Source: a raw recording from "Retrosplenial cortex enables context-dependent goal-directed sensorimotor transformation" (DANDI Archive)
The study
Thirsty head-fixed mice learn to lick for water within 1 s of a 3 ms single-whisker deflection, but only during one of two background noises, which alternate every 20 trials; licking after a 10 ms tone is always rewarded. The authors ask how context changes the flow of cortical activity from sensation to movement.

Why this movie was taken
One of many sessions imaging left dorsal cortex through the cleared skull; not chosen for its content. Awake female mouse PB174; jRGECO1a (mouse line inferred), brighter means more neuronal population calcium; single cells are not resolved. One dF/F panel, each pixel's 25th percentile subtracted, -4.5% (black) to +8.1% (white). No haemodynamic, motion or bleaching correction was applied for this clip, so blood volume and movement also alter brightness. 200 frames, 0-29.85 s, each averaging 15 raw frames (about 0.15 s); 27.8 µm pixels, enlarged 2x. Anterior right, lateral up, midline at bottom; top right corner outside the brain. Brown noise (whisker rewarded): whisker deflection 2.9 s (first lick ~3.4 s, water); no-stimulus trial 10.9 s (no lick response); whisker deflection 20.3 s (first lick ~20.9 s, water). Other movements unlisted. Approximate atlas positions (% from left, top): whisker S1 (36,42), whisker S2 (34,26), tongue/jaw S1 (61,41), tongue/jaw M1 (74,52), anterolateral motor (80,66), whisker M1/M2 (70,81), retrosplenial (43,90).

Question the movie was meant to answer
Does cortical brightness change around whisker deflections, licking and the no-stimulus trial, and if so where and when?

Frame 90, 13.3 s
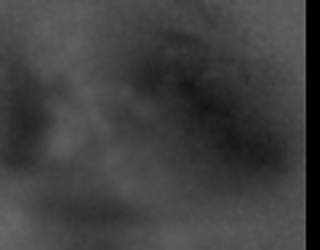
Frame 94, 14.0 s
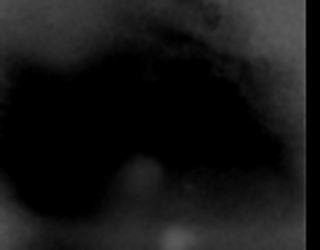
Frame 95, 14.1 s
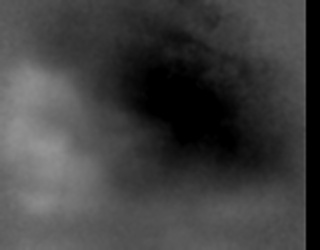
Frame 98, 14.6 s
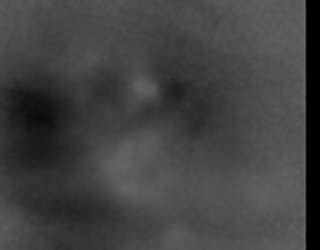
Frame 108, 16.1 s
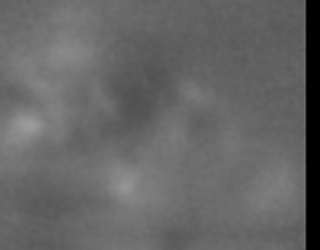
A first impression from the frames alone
An awake cortex-wide collapse below the display floor and reversal within a fraction of a second, with no listed event. Seen: cortex dims at 13.3-13.5 s, most of it is below the floor at 14.0 s, and posterior cortex is the brightest area by 14.1 s while anterior somatosensory and orofacial cortex stays black. At 14.4 s only a compact hole remains near tongue/jaw S1. No other moment shown is comparable. Established: blood volume alone is too slow for the last step and the rebound, and synchronized pauses with rebound occur in quiet wakefulness. Inference: a near-global OFF period or brief microarousal/sleep-like event in a task-engaged mouse. An abnormal synchronous discharge blurred by 15-frame averaging, or axial brain movement, could also do this. The true depth is clipped.

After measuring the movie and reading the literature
A brief near-whole-cortex dimming in an awake mouse
Between trials, calcium brightness over nearly the whole left cortex of one awake mouse faded for about a second and the back recovered before the front; broad but less complete dips occurred nine times in three other calcium-imaged mice, but whether any of them is a drowsy pause in nerve-cell activity was not tested.

No measure of behaviour, pupil, spiking or raw fluorescence was available, so what follows describes brightness; cause is inference.

Two to three seconds after a no-stimulus trial without a lick, the left cortex of mouse PB174 dims. Mean dF/F goes from -0.85% in frame 89 to -3.42% in frame 94, when 90% of the field is more than 2% below its own median. Just over half is regained in one frame. The depth is clipped.

It is less abrupt than described. A small tongue/jaw patch darkens in frame 89 and the dark zone spreads through orofacial, frontal and whisker cortex for most of a second. Posterior cortex, which had dipped shortly before, is also partly dim from frame 90 and bottoms in frame 94. It then rises at least 6.4% in one frame while the front stays dark; the anterior zone recovers last. The 'spared' island is itself 3-4% down.

No frames repeat, and an edge template that flags licking is flat at the lower-left edge. Its midline value is slightly negative and the corner fell by 0.4%, so a small displacement is not excluded. Averaging cannot make a six-frame fall but may hide a brief spike.

Near-complete extent was seen in 0 of 5 other movies. Broad dips over half the field occurred nine times in three of four other calcium movies (PB173 1, PB178 3, PB188 5), not in this mouse's second session and not in the one tdTomato movie. They are not uniform: spatial match runs from 0.40 to 0.90 in those nine, and which area falls first varies.

The tdTomato comparison cuts both ways. The rebound is far beyond it (posterior rise 6.3 against 1.6% per frame). The fall is not: whole-field one-frame and six-frame falls are equal. So the rebound is probably calcium and the ramp may be partly blood. That control is one mouse with unstable light at the edge.

My best guess, about even odds, is a quiet-state, down-state-like reduction of activity. The main rival is behaviour-linked orofacial suppression, known from this group after a whisker cue. A microsleep is untested; a seizure-like discharge is unlikely but not excluded.

The source passages I read describe no spontaneous dips. The nearest paper opened, PMC5401891, maps cortex-wide slow waves toward awakening and says they occur in resting wakefulness; awake up/down transitions are also known. This is a new case of a known kind. Raw frames with pupil and jaw traces over whole sessions would settle it.

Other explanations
(1) Behaviour-linked suppression of orofacial cortex (withheld licking, end of jaw/whisker movement): about 20%. For: territory; real firing suppression there in PMC8285666. Against: no listed stimulus, and visual cortex takes part. Untested: face and licks.
(2) Blood-volume dimming of the ramp, with a neuronal rebound: about 17% as main cause of the fall, likely a contributor. For: no correction; tdTomato falls equally fast over the whole field. Against: area-shaped dark zones, one-frame posterior rebound.
(3) Axial/rigid movement or defocus: about 8%. For: slightly negative midline template and 0.4% corner shift at f94. Against: flat lower-left template; front and back have opposite sign in f95. Raw images needed.
(4) Abnormal synchronous discharge blurred by averaging: about 4%. Against: only modest medial brightening at f86, slow spread. A spike shorter than 0.15 s is not excluded.
(5) Illumination dropout or splice: <1%.
Averaging, scaling, excerpting: 15-frame averaging cannot create a 6-frame fall but can hide a brief spike or change the order inside 0.15 s. Subtracting a fixed 25th percentile per pixel shifts offsets, not changes in time. Display floors differ (-2.5 to -7.0%) and censor depth. A 30 s excerpt cannot show rarity.

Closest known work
Nearest: PMC5401891 (opened in passages): voltage imaging of cortex-wide slow-wave motifs from anaesthesia to awakening, one from somatosensory to visual cortex; says slow waves also occur in resting wakefulness. Same: hemisphere-scale slow events. Differs: voltage, depolarising half-waves, awakening from barbiturate.
PMC5444901: frequent up/down transitions in awake quiet mice; single-cell patch, not mapped.
PMC10015011: fronto-lateral to parietal-medial global waves, fewer awake, with sleepy phases; voltage.
PMC8285666: same group; tjS1/tjM1 calcium and firing suppression after a whisker cue; stimulus-locked, not cortex-wide.
PMC7758730: global 3-6 Hz fluctuations tied to low engagement; no single deep dip.
PMC9876570: awake peri-ripple hyperpolarisation, strongest in retrosplenial; here retrosplenial is less affected.
PMC12632314: induced OFF periods awake; cites local sleep in awake rats (PMC3085007, could not be opened).
Left as new: only the description of such a dip in jRGECO1a widefield during this task.

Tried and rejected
Duplicate frames: none. Illumination drop: corner shift about 0.4%. Lick-type displacement: not found at lower-left edge; midline slightly negative. Uniqueness: rejected for broad dips (9 events, 3 other mice), kept for >=90% extent. Fixed order of areas: not supported. Independent posterior dip: not supported, r 0.52-0.75. Fall speed as proof against blood: failed, tdTomato equals it. tdTomato control: one mouse, with light changes at the edge, hence weak. Not possible: unclipped depth, raw frames, pupil, face, LFP.

